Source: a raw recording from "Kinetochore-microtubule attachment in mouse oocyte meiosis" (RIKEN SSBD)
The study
The authors ask how the stability of kinetochore-microtubule attachments is regulated in space and time during meiosis I in mouse oocytes, and test the part played by Aurora B/C kinase, among other regulators.

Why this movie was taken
It is one raw recording of many, from a set in which AZD1152, an Aurora B/C inhibitor, was added 3 h after nuclear envelope breakdown. The file name contains "AZD", but the frame of addition is not recorded and the set may include untreated controls, so treatment here is not certain. It is one of two recordings in its session, probably consecutive parts. Left: confocal fluorescence, a maximum projection of 17 planes 1.5 µm apart; green is mEGFP-CENP-C (kinetochores), magenta is H2B-mCherry (chromosomes). Depth is lost in the projection. Right: transmitted light, middle plane only. Microtubules are not labelled. Scale 0.119 µm per pixel, field 30 µm. 150 frames, about 5.14 min apart, 0 to 766.5 min from the first frame; the stage at the start is not recorded. Seven frames are missing and black. Jumps of the whole field are probably microscope re-centring. Images are smoothed with fixed contrast; bleaching is uncorrected, so fading may not be biological.

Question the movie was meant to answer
How do the chromosomes and kinetochores of this oocyte move and arrange themselves over time in an experiment testing Aurora B/C inhibition?

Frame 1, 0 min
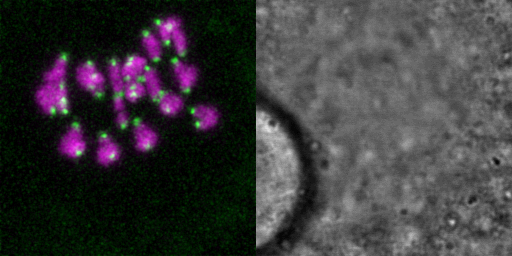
This is a mouse oocyte in meiosis I, when homologous chromosomes, joined by crossovers as bivalents, must be pulled to opposite spindle poles. H2B-mCherry marks the chromatin and mEGFP-CENP-C the inner kinetochores. Each homolog carries two sister kinetochores that normally act as one unit, so a correctly attached bivalent has one kinetochore pair facing each pole. Mouse oocytes lack centrosomes, and other work shows that their spindle assembles from many microtubule-organizing centres and becomes bipolar over hours, with many early attachments being wrong. Aurora B/C phosphorylates kinetochore proteins and loosens microtubules, allowing correction. Inhibiting it should stabilise attachments, including faulty ones, though whether this oocyte was treated is uncertain.

The oocyte now appears to be in prometaphase. Its chromosomes are condensed and mostly separate, spread over about 20 µm with no tight metaphase plate, and no nuclear outline is evident in transmitted light. Many bivalents carry CENP-C at two opposite ends, so homologs are still joined, and some ends resolve into sister dots. Several bivalents lie roughly parallel and a few are drawn out, most clearly a slender central one, unless bivalents overlap in the projection. Spindle forces are probably already pulling on some kinetochores, but without labelled microtubules, attachment remains an inference.

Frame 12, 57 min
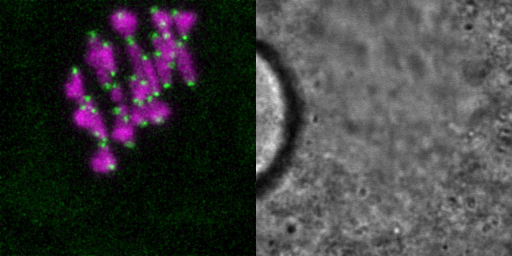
The bivalents are turning onto a shared axis, which suggests that the spindle has become more clearly bipolar and now pulls homologous kinetochores in opposite directions. Most reorganisation occurs by 31 min: scattered bivalents draw together, the group narrows from about 21 to 15 µm across, and many become parallel, with CENP-C at opposite ends. From then to 57 min they keep this order while shifting past one another, so attachments are probably still changing or their pulling forces remain unbalanced.

Congression is incomplete. Bivalents remain staggered over nearly 19 µm along the axis, with rounded ones at both extremities, perhaps near the poles, each with kinetochores facing the group. They may be unevenly attached to one pole. Two small chromatin masses in the centre, with CENP-C at their outer ends, may be the slender bivalent stretched thin between its homologs, although overlap makes this uncertain. Slow alignment is normal in mouse oocytes, so this does not reveal whether Aurora B/C is inhibited.

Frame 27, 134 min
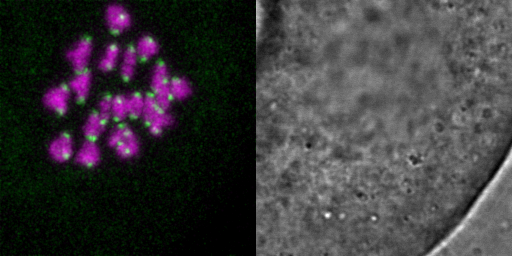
The bivalents keep rearranging but do not form a metaphase plate, so balanced pulling from the two poles has not brought them to the spindle midzone. The group still spans about 19 µm along its axis and has loosened slightly sideways, to about 17 µm. Up to 108 min many bivalents remain long and parallel; by 123-134 min more are short, rounded and separate. This suggests weaker stretch between homologous kinetochores, although bivalents tilting in depth would also shorten in projection. Most isolated bodies still carry CENP-C at two ends, so anaphase has not visibly begun.

Several central bivalents now lie in a short row, perhaps partial congression, while a rounded bivalent stays at one extremity throughout. At the other, an outlier at 72-82 min appears back beside neighbours by 93 min, so position is not fixed for all. Attachments are probably uneven or turning over, but this does not establish Aurora B/C inhibition. The small central masses cannot be traced reliably, so the earlier idea of one greatly stretched bivalent remains unsupported.

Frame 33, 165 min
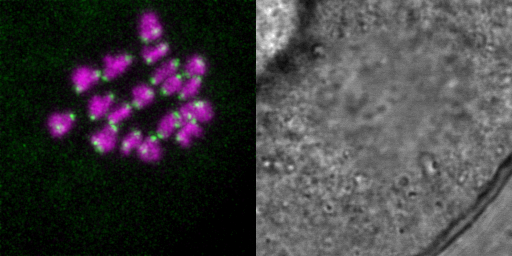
The spindle is probably turning, carrying its bivalents with it. Between 134 and 159 min the homolog axes swing together by roughly 30°, in small steps, while many bivalents keep their neighbours. Such coordinated turning fits a change in spindle orientation better than twenty independent reattachments. The large round inclusion shifts the same way around the chromosomes by only about 10°, so rolling of the whole oocyte probably contributes less.

Alignment has not improved. The short central row seen at 134 min breaks up by 144 min, so it was not lasting congression. One flank bivalent moves away from the group, its gap to the nearest neighbour growing from about 1 µm at 139 min to 3 µm at 149 min and shrinking again to 1.5 µm by 165 min, so the pull on it is probably unbalanced and still changing. Bivalents line up side by side at 159 min, with CENP-C in parallel rows, but regroup within one frame and remain staggered over about 19 µm along the new axis. Several central bivalents look elongated again at 149-159 min, so the earlier rounding was not a lasting loss of stretch. About 19 bodies can be distinguished, close to the 20 bivalents expected, and homologs remain joined. Persistent misalignment is compatible with Aurora B/C inhibition but does not show it.

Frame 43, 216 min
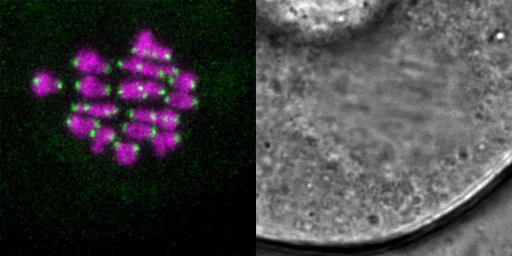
The bivalents are now more strictly co-oriented, as if opposing poles pull on their homologs along one axis. After a brief steeper tilt with shorter bivalents at 175 min, their axes swing back past their former direction and become almost parallel by 206-216 min, many elongated with CENP-C at opposite ends. Fine striations run the same way through the organelle-poor zone in transmitted light, probably spindle fibres, though the chromosomes could contribute. At the flanks, some rounded bivalents keep both kinetochores toward the spindle while their arms bulge outward, as expected if the spindle holds kinetochores but excludes arms.

Orientation has improved but congression has not: bivalents sit end to end rather than in one plate, and the outlier at one extremity moves slightly farther from its neighbours after 206 min. From 175 to 216 min a large round body beside the spindle turns the same way by roughly 30°, but the homolog axes turn by nearly 70°. Rolling of the whole oocyte or its cytoplasm may therefore explain part of this turn, with the spindle probably turning as well. Homologs remain joined.

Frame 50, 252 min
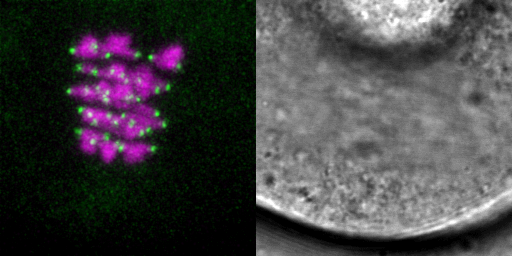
Congression finally begins: the two poles appear to be pulling the bivalents closer to the spindle midzone. The group shortens along its axis from about 19 to 13-14 µm, most of it by 231 min and the rest by 242 min, while its width changes little. The long-standing outlier moves inward by 226 min and appears to join two flank bivalents in an end-to-end row by 237 min, so its displaced position was not permanent.

By 242-247 min the bivalents form parallel ranks about three deep, with outer kinetochores roughly level along both edges. At 252 min the ranks overlap more, though one flank bivalent still lies toward one pole and no single plate exists. Spindle tilt in depth could shorten the group, but the outlier's relative movement and the persistently long ranks argue against tilt alone.

Homologs appear to remain joined. Attachments or pulling forces are probably still adjusting. Late congression does not settle whether Aurora B/C is inhibited.

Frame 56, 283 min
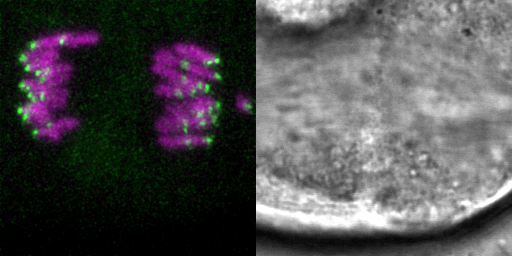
The oocyte enters anaphase I, so homologs part and move toward opposite poles. Separase has probably cleaved arm cohesin, while protected cohesin near the centromeres should keep sisters together.

Until 268 min the bivalents are still in ranks, some displaced toward one pole, so the oocyte starts anaphase without a tight metaphase plate. Two small chromosomes start to emerge on opposite sides of the group at 273 min; by 278 min they are about 20 µm apart, each with CENP-C facing outward. They are probably homologs of one small bivalent, perhaps held by little cohesin.

The rest separate by 283 min: the main kinetochore fronts go from about 12 to 23 µm apart in one frame, roughly 1 µm/min per side. CENP-C leads and arms trail. A long flank chromosome or overlapping pair trails farthest, but no chromatin visibly bridges the gap. One early mover remains ahead of its group; its partner may have left the field.

Anaphase despite misalignment fits weakened checkpoint control under Aurora B/C inhibition, but mouse oocytes normally tolerate some misalignment, so treatment remains uncertain.

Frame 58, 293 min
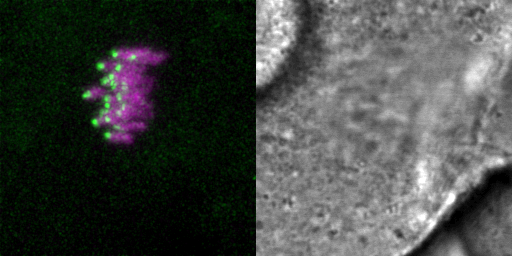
Anaphase I continues as the two homolog sets are drawn farther apart. The chromatin-free gap widens from about 9 to 15 µm by 288 min, roughly half the previous frame's rate, probably as spindle elongation adds to poleward movement. By 293 min only one set is in view, so complete segregation cannot be checked.

In that set CENP-C still leads toward the pole. Two small chromosomes lead by about 3 µm at 288 min; one is probably the early mover thought to have left the field. By 293 min only one stands out. The long flank chromosome's two CENP-C spots close from about 3.4 to 2.1 µm, favouring two overlapping chromosomes with a laggard catching up. The arms bunch together.

The nearby cortex is smooth at 283 min but bends inward by 288-293 min, perhaps the start of polar body cytokinesis. Aurora B/C inhibition often impairs this step, so a completed furrow would argue against strong inhibition.

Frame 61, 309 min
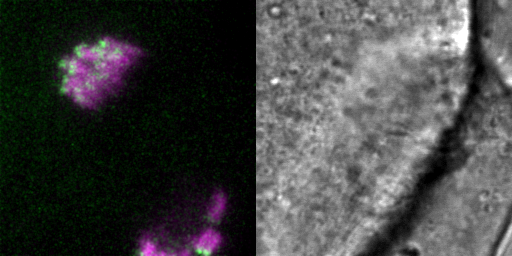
The oocyte is probably beginning the unequal cytokinesis that pinches off a first polar body. The second homolog set comes back into view from 298 min, and in the transmitted-light plane a dark line runs between the two sets. It may be the furrow, although an out-of-focus cell edge would look similar. No chromatin bridges the gap, but one plane cannot show whether the cytoplasmic link is severed.

Chromosome separation has stopped growing, with the gap about 15-17 µm at 303-309 min against 15-16 µm at 288 min. In the retained set the early mover is reabsorbed and the arms merge into a rounded mass about 10 × 7 µm, while CENP-C turns with the division axis to face obliquely away from the dark line. Clustering at the pole probably explains this, although tilt also shortens the set. About 20 CENP-C spots can be resolved in it, as expected if 20 homologs each keep their sister kinetochores together. The second set looks looser, but faint chromatin between its brighter chromosomes shows that part of it lies outside the imaged depth, so laggards cannot be judged.

The start of cytokinesis argues only weakly against strong Aurora B/C inhibition, because the polar body could still be resorbed.

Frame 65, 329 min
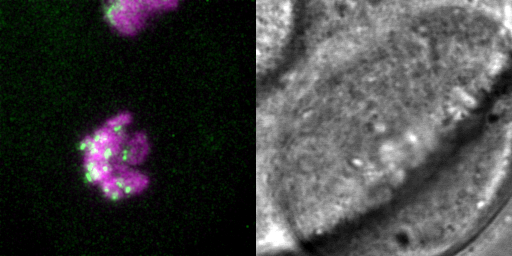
The oocyte appears to be enclosing the second homolog set in a polar body. A curved boundary becomes clear between the two sets at 314-319 min, and by 329 min it outlines an oval compartment about 30 µm long around that set, large for a first polar body. The dark line does not bound this compartment: the set lies beyond it at 309 min, across it at 314 min and on its inner side by 324 min, and a second arc continues on its far side. It is therefore more likely an out-of-focus edge than the furrow. Abscission cannot be judged here.

The gap between the sets falls from about 15 to 9 µm by 319 min and then holds, mostly because the second set comes fully into the imaged depth and the division axis turns, so segregation has probably stopped. Now fully visible, its chromosomes form a C of condensed arms with CENP-C mainly along the outer rim. A resolved CENP-C pair on one chromosome at 329 min is consistent with sisters staying together, as meiosis I requires. Progress toward extrusion still argues against strong Aurora B/C inhibition.

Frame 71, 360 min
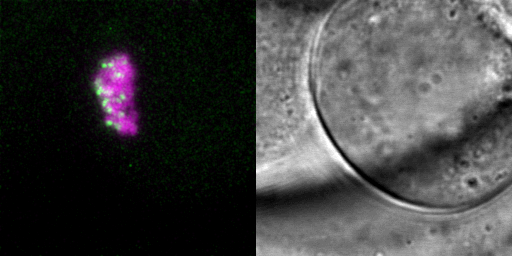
The polar body appears to be rounding up as its membrane closes around the second homolog set. Its outline becomes a sharp, nearly circular arc by 350-360 min, probably as cortical tension shapes a cell less constrained by the oocyte. At least 23 µm of it is visible in this plane, and its arc fits a circle roughly 30 µm across, large for a first polar body. A changing focal plane could contribute, and abscission still cannot be confirmed.

Inside, the chromosomes pack together: the C fills in and narrows from about 8 to 5 µm while staying about 10 µm long. The separate inner chromosome merges with the mass by 355 min, and CENP-C remains biased to the outer side, although turning in depth could add to the narrowing. Chromatin stays condensed, with no nucleus evident. The partner set drifts from view.

The dark band crosses the rounded compartment and continues outside it, so it is probably an out-of-focus edge or shadow and does not divide the polar body.

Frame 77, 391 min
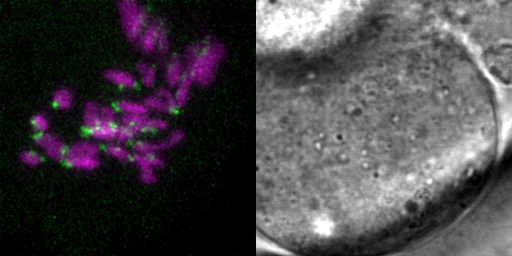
The polar body's chromosomes spread apart, probably because microtubules now capture and pull them individually. The set stays compact until 365 min, then loosens from 370 min, lengthening from about 12 to 16 µm by 381 min as individual condensed chromosomes emerge. Many carry CENP-C at one end with the arms trailing, as expected of sister pairs released from bivalents; an early, poorly ordered meiosis II spindle could do this.

The oocyte's own set returns to view from 370 min and by 391 min lies against or over the first, leaving no clear gap; together they span about 24 µm or more. This is more likely overlap in depth than merging: in transmitted light the polar body keeps a sharp curved edge, with the oocyte's granular cytoplasm outside it, and the two sets differ strongly in CENP-C signal, although the oocyte's set may be partly outside the imaged depth. A cytoplasmic link outside this plane cannot be excluded. In other work, mouse oocytes with Aurora B and C function disrupted begin to extrude a polar body and then retract it [PMC3937256]; no retraction is visible here.

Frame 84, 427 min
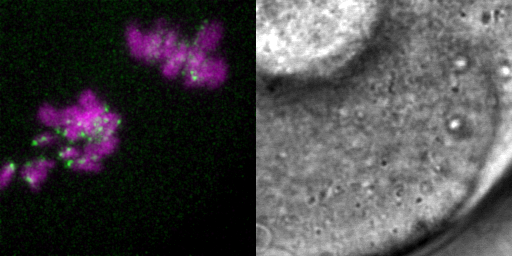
The polar body's chromosomes string out and then regather, as if microtubules pull on them without a stable common axis. They form a chain about 20 µm long, then most collect by 427 min into a roughly 10 µm mass, with at least two outside it. CENP-C spots are scattered through the mass, suggesting that kinetochores are no longer drawn toward one pole, as in early meiosis II, although an end-on view could look similar.

The oocyte's set separates from them in projection, so the sets did not merge. They overlap or touch until 401-406 min, are linked at 412 min only by thin chromatin, probably stretched or overlapping arms, and then part, the gap growing from about 4 µm at 417 min to 6 µm at 427 min. The polar body's curved edge stays visible beside the oocyte's set, but no membrane can be followed directly between the two groups, so a remaining cytoplasmic link is possible.

A few chromosomes at the near side of the oocyte's set carry CENP-C about twice as bright as the rest of that set and as bright as the polar body's, so they are probably polar body chromosomes lying over it. One of these, still separate at 412 min, overlaps the set by 422 min.

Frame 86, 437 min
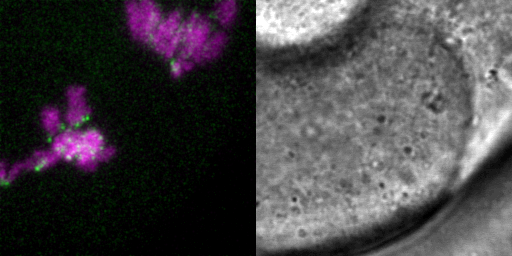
The polar body's chromosomes are reorganising, probably as microtubules gather most of their kinetochores. The roughly 10 × 10 µm mass tightens to a core about 7 × 5 µm, mainly by 437 min, although tilt in depth could exaggerate this. Two chromosomes on the side nearer the oocyte's set keep CENP-C against the core while their arms stick out, as expected if kinetochores are drawn inward and arms excluded. On the opposite side, the separate outliers become a thin tail at least 7 µm long, with CENP-C along it and at its far end, so some kinetochores may be pulled the other way. This could be early meiosis II spindle assembly, still without a plate.

The gap between the two sets widens from about 6 to 8 µm. By 437 min a sharper curved boundary in transmitted light encloses the compacting set and crosses near the oocyte's set, which supports two separate cells.

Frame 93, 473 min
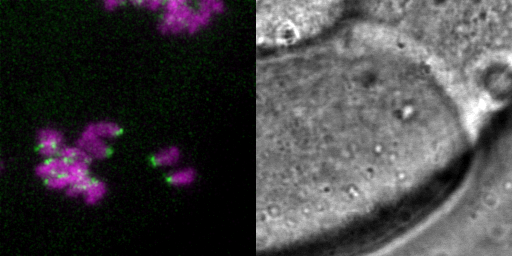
Microtubules in the polar body are probably moving stray chromosomes by their kinetochores. Two single chromosomes become distinct near the edge of the oocyte's set by 448 min and travel side by side toward the compact set with CENP-C leading and arms trailing; one shows two dots at 453 min, so its sisters remain paired. Their CENP-C is as bright as that of the compact set and about twice as bright as in the oocyte's set, so they probably belong to the polar body and had overlapped the oocyte's set in depth. The nearer one closes on the compact set from about 6 to 3 µm by 458 min, but the gap reopens to about 5 µm by 463-473 min, so the pull is not steadily inward. From 463 min one chromosome of the set, and later two, points its CENP-C back at the strays, suggesting a microtubule focus between. The earlier tail resolves into separate chromosomes with CENP-C facing away, probably pulled elsewhere. No plate forms, as in disordered early meiosis II.

The sets lie roughly 12-15 µm apart, and a bright gap now divides the cells in transmitted light, which favours separate cells. Unequal segregation is therefore not supported by these strays, and Aurora B/C inhibition remains unproved.

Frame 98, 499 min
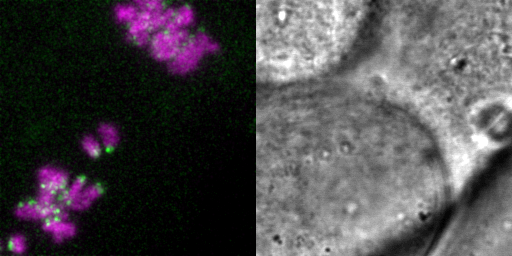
The microtubules in this cell are probably still pulling chromosomes in competing directions, with no stable bipolar spindle. At 478 min at least one chromosome stretches from the compact set in a thin arch, its CENP-C end beside the inward-facing kinetochores of the two strays. This convergence supports a microtubule focus between them. By 484 min four chromosomes lie outside the set, so it has lost members rather than simply hauling strays in. They regroup in every frame: at 489 min one points its CENP-C back at the set, and at 494 min others form a tail. At 499 min two face the set from about 3 µm away and a third lies beyond its opposite side. Individual identities cannot be traced.

The core resembles a rosette, with most CENP-C inside and arms outward, perhaps around a poorly separated pole. The other set stays clustered, retaking one outlier. A persistent boundary separates the sets, favouring distinct cells. This disorder does not prove Aurora B/C inhibition.

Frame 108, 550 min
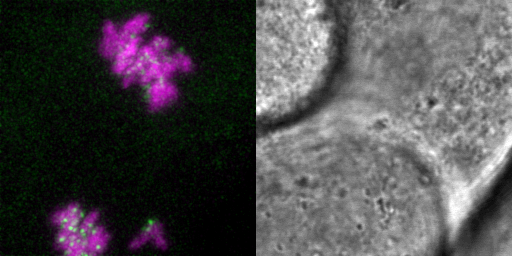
Microtubules in the polar body are probably still pulling its chromosomes in several directions, so this set holds no lasting plate. At 509-514 min kinetochores of the outlying chromosomes converge away from the set, and one drags chromatin out as a thin strand. By 525 min the strand is free, and its CENP-C meets a neighbour's at one point with arms trailing. So any microtubule focus is not fixed between strays and set but moves or is one of several.

The main mass briefly forms a bar about 11 µm long at 525 min, CENP-C along its midline and arms on both sides: its nearest approach to a plate, lost by 535 min. Two outliers with CENP-C facing inward reach the set by 540 min, so recapture continues. At 550 min a V-shaped body lies apart, CENP-C at its apex, as expected of sister chromatids joined only near the centromere, though two chromosomes could look alike.

The oocyte's own set behaves differently. In the cell with the large round inclusion it keeps an elongated outline, about 13 × 8 µm when fully in view at 545-550 min, with chromosomes side by side across it, as if a more stable spindle were gathering them. Aurora B/C inhibition remains unproved.

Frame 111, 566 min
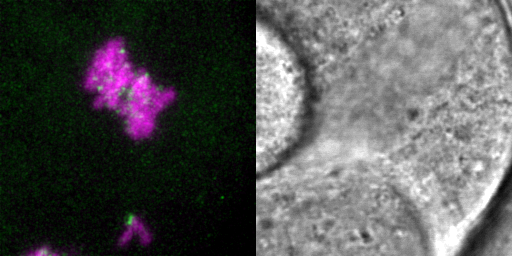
Microtubules probably hold the oocyte's own chromosome set across a spindle, while in the polar body they pull a lone chromosome away from its group. The oocyte's set, in the cell with the large round inclusion, stays about 12-13 µm long. At 556 min several chromosomes lie side by side across its length, resembling a rough metaphase II plate, and by 566 min a smooth, organelle-poor zone runs across the bar, as expected of a spindle seen from the side. The order is imperfect: CENP-C is scattered between the midline and both edges, and by 566 min the chromosomes bunch into two clumps around a narrow waist. They remain connected, so this is not anaphase.

In the polar body the V-shaped body keeps its form, with CENP-C at its apex, which favours sisters joined near the centromere over chance overlap. Its gap to the oocyte's bar closes by about 4 µm in 16 min, with CENP-C leading toward the boundary between the cells, as expected of kinetochore pulling, although rotation could contribute. Its companions have mostly left view, so their order cannot be judged.

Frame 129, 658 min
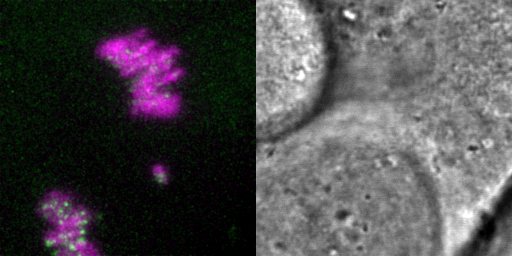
The oocyte's own chromosome set has probably settled into metaphase II arrest, with microtubules holding sister chromatids across a spindle but not separating them. The two clumps seen at 566 min close into side-by-side chromosomes by 581 min, and the group stays a bar about 12 µm long through 658 min. Striations cross it in the organelle-poor zone at 581 and 628 min, as expected of spindle fibres. Alignment remains imperfect: chromosomes jut out at 628-643 min, and the bar is bent at 658 min. Mouse eggs normally wait here for fertilisation, so the pause alone does not indicate Aurora B/C inhibition.

In the polar body, the lone V-shaped chromosome opens at its CENP-C focus by 581-612 min, further suggesting sister chromatids joined near the centromere. It remains isolated near the cell edge; its compact form at 658 min probably reflects tilt or partial loss from the imaged depth. Its former companions stay condensed and clustered, with scattered CENP-C and no clear plate, so the two cells differ in how well they order their chromosomes.

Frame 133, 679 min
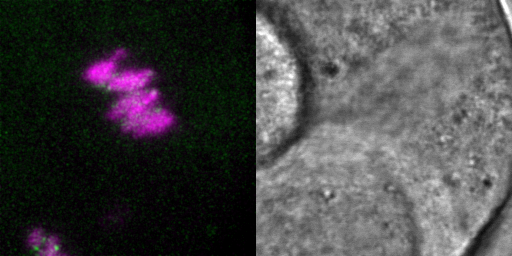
Microtubules probably still hold the oocyte's chromosome set at metaphase II, because its chromosomes stay together as a bar about 12 µm long, with no lasting split. The bend is gone by 679 min. In that frame the bar looks slightly slimmer, about 6 µm across against 7 µm, with chromosomes in staggered, parallel slabs, although turning in depth could produce the same change. A broad organelle-poor band with faint striations now crosses the bar in the direction the slabs point, which supports a spindle seen side-on. Alignment stays loose: one chromosome juts from one end at 664 min and draws back, and a thin arm projects from the opposite end at 679 min.

In the polar body, kinetochores are probably still being pulled away from the cluster: by 669 min an elongated chromosome stands apart, CENP-C at its far end and arms trailing. The lone chromosome fades steadily, most likely by leaving the imaged depth as its cell rolls. Neither outcome decides whether Aurora B/C is inhibited.

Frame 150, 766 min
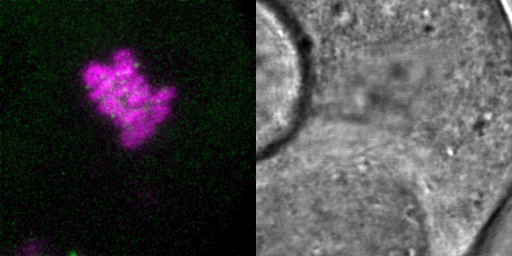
The oocyte's set probably remains in metaphase II arrest, with microtubules holding its chromosomes loosely across the spindle without separating their sisters. The group stays connected for these 87 minutes and is still about 12 µm long. Several chromosomes lie in parallel slabs across it, but pulling remains uneven: at 720 min at least three protrude toward one pole, most are gathered back by 736 min, and the group looks slim at 751 min before broadening to about 7-8 µm by 766 min. Turning in depth may exaggerate this. An organelle-poor zone persists around the set, but its faint, scattered CENP-C prevents a check on whether each sister faces its own pole.

In the polar body, the lone chromosome reappears as a rod with CENP-C at one end at 710 min and as a V with CENP-C at its apex at 730-741 min, so its earlier fading reflected leaving the imaged depth. At 756 min two bodies, each with its own CENP-C spot, lie about 4 µm apart where it had been, with a combined chromatin signal close to that of the V. Its sisters may have come apart, or it may have been two chromosomes all along; the pair is seen in one frame only before leaving the imaged depth.

The recording ends with homologs separated but the oocyte's alignment still loose, compatible with Aurora B/C inhibition yet not proof of it.

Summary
In meiosis I, spindle microtubules pull homologous kinetochores toward opposite poles, while chromosome cohesion holds each bivalent together. From 0 to 57 min, scattered bivalents gathered and began to co-orient. They kept regrouping without forming a plate, drew closer along the spindle axis from 216 to 231 min, and formed parallel ranks at 242-252 min. Anaphase I began at 273 min, when two small homologs parted, and the rest followed by 283 min, CENP-C leading and no chromatin bridge visible.

A large rounded compartment, probably the first polar body, enclosed one set by 360 min. The sets overlapped in projection at 391-401 min, then parted; a persistent boundary favours two separate cells. From 370 to 550 min the polar body's chromosomes scattered, and single ones left and rejoined the group. Strays seen near the oocyte's set carry CENP-C as bright as the polar body's and about twice as bright as the oocyte's, so they are probably polar body chromosomes.

The oocyte's own set, in the cell with the large round inclusion, formed a bar by about 550 min that persisted to 766 min, probably in metaphase II arrest. In the polar body at 756 min, a lone V-shaped chromosome gave way to two bodies about 4 µm apart, perhaps separated sisters.

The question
The movie answers the movement question partly and the Aurora B/C question not at all. Bivalents co-oriented along one axis but stayed staggered, reaching ranks rather than a single plate (252 min), and homologs still separated at 273-283 min with kinetochores leading. About 20 CENP-C spots resolve in each set at 293-329 min, compatible with an equal split but not proof. Another recording from this session ends with nearly the same chromosome layout and shows the nuclear envelope breaking down about 2.5 h before its end. This movie therefore probably starts 2.5 h or more after breakdown, close to the 3 h stated for drug addition.

Inner kinetochores show orientation and inferred pulling, not attachment stability, because microtubules are unlabelled. Imperfect alignment is compatible with Aurora B/C inhibition, but mouse oocytes can enter anaphase with a few misaligned bivalents [PMC3898714]. Oocytes with Aurora B and C function disrupted can start and then retract a polar body [PMC3937256]; this one appears to persist to 766 min, which argues against strong inhibition. Uncertain treatment, chromosomes leaving view and lost depth prevent attribution to the drug or a full segregation count.

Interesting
First, the probable polar body is very large: its arc at 360 min fits a circle roughly 30 µm across. Another oocyte of this session also made a broad polar body and also contains a large round inclusion. The spindle may have divided the cell too far from the cortex, or the inclusion, perhaps injection oil, may have obstructed it. I am fairly sure of the size but not the cause. Imaging whole oocytes with spindle and membrane labels, with and without the inclusion, would test this.

Second, one small bivalent separated about one frame before the others (273-278 min). Little arm cohesin or a crossover near the chromosome end could explain it. I am moderately sure of the timing. Labelling cohesin, crossover sites and chromosome identity would test this.

Third, the two cells organise their chromosomes differently: the polar body's scatter (370-550 min), while the oocyte's form a bar (550-766 min). The other oocyte shows the same contrast, so it is not peculiar to this one. Polar bodies may inherit too few spindle organisers or lose spindle-assembly capacity. I am fairly sure of the contrast but not its cause. Continuous whole-cell imaging of tubulin and pericentrin would test it.

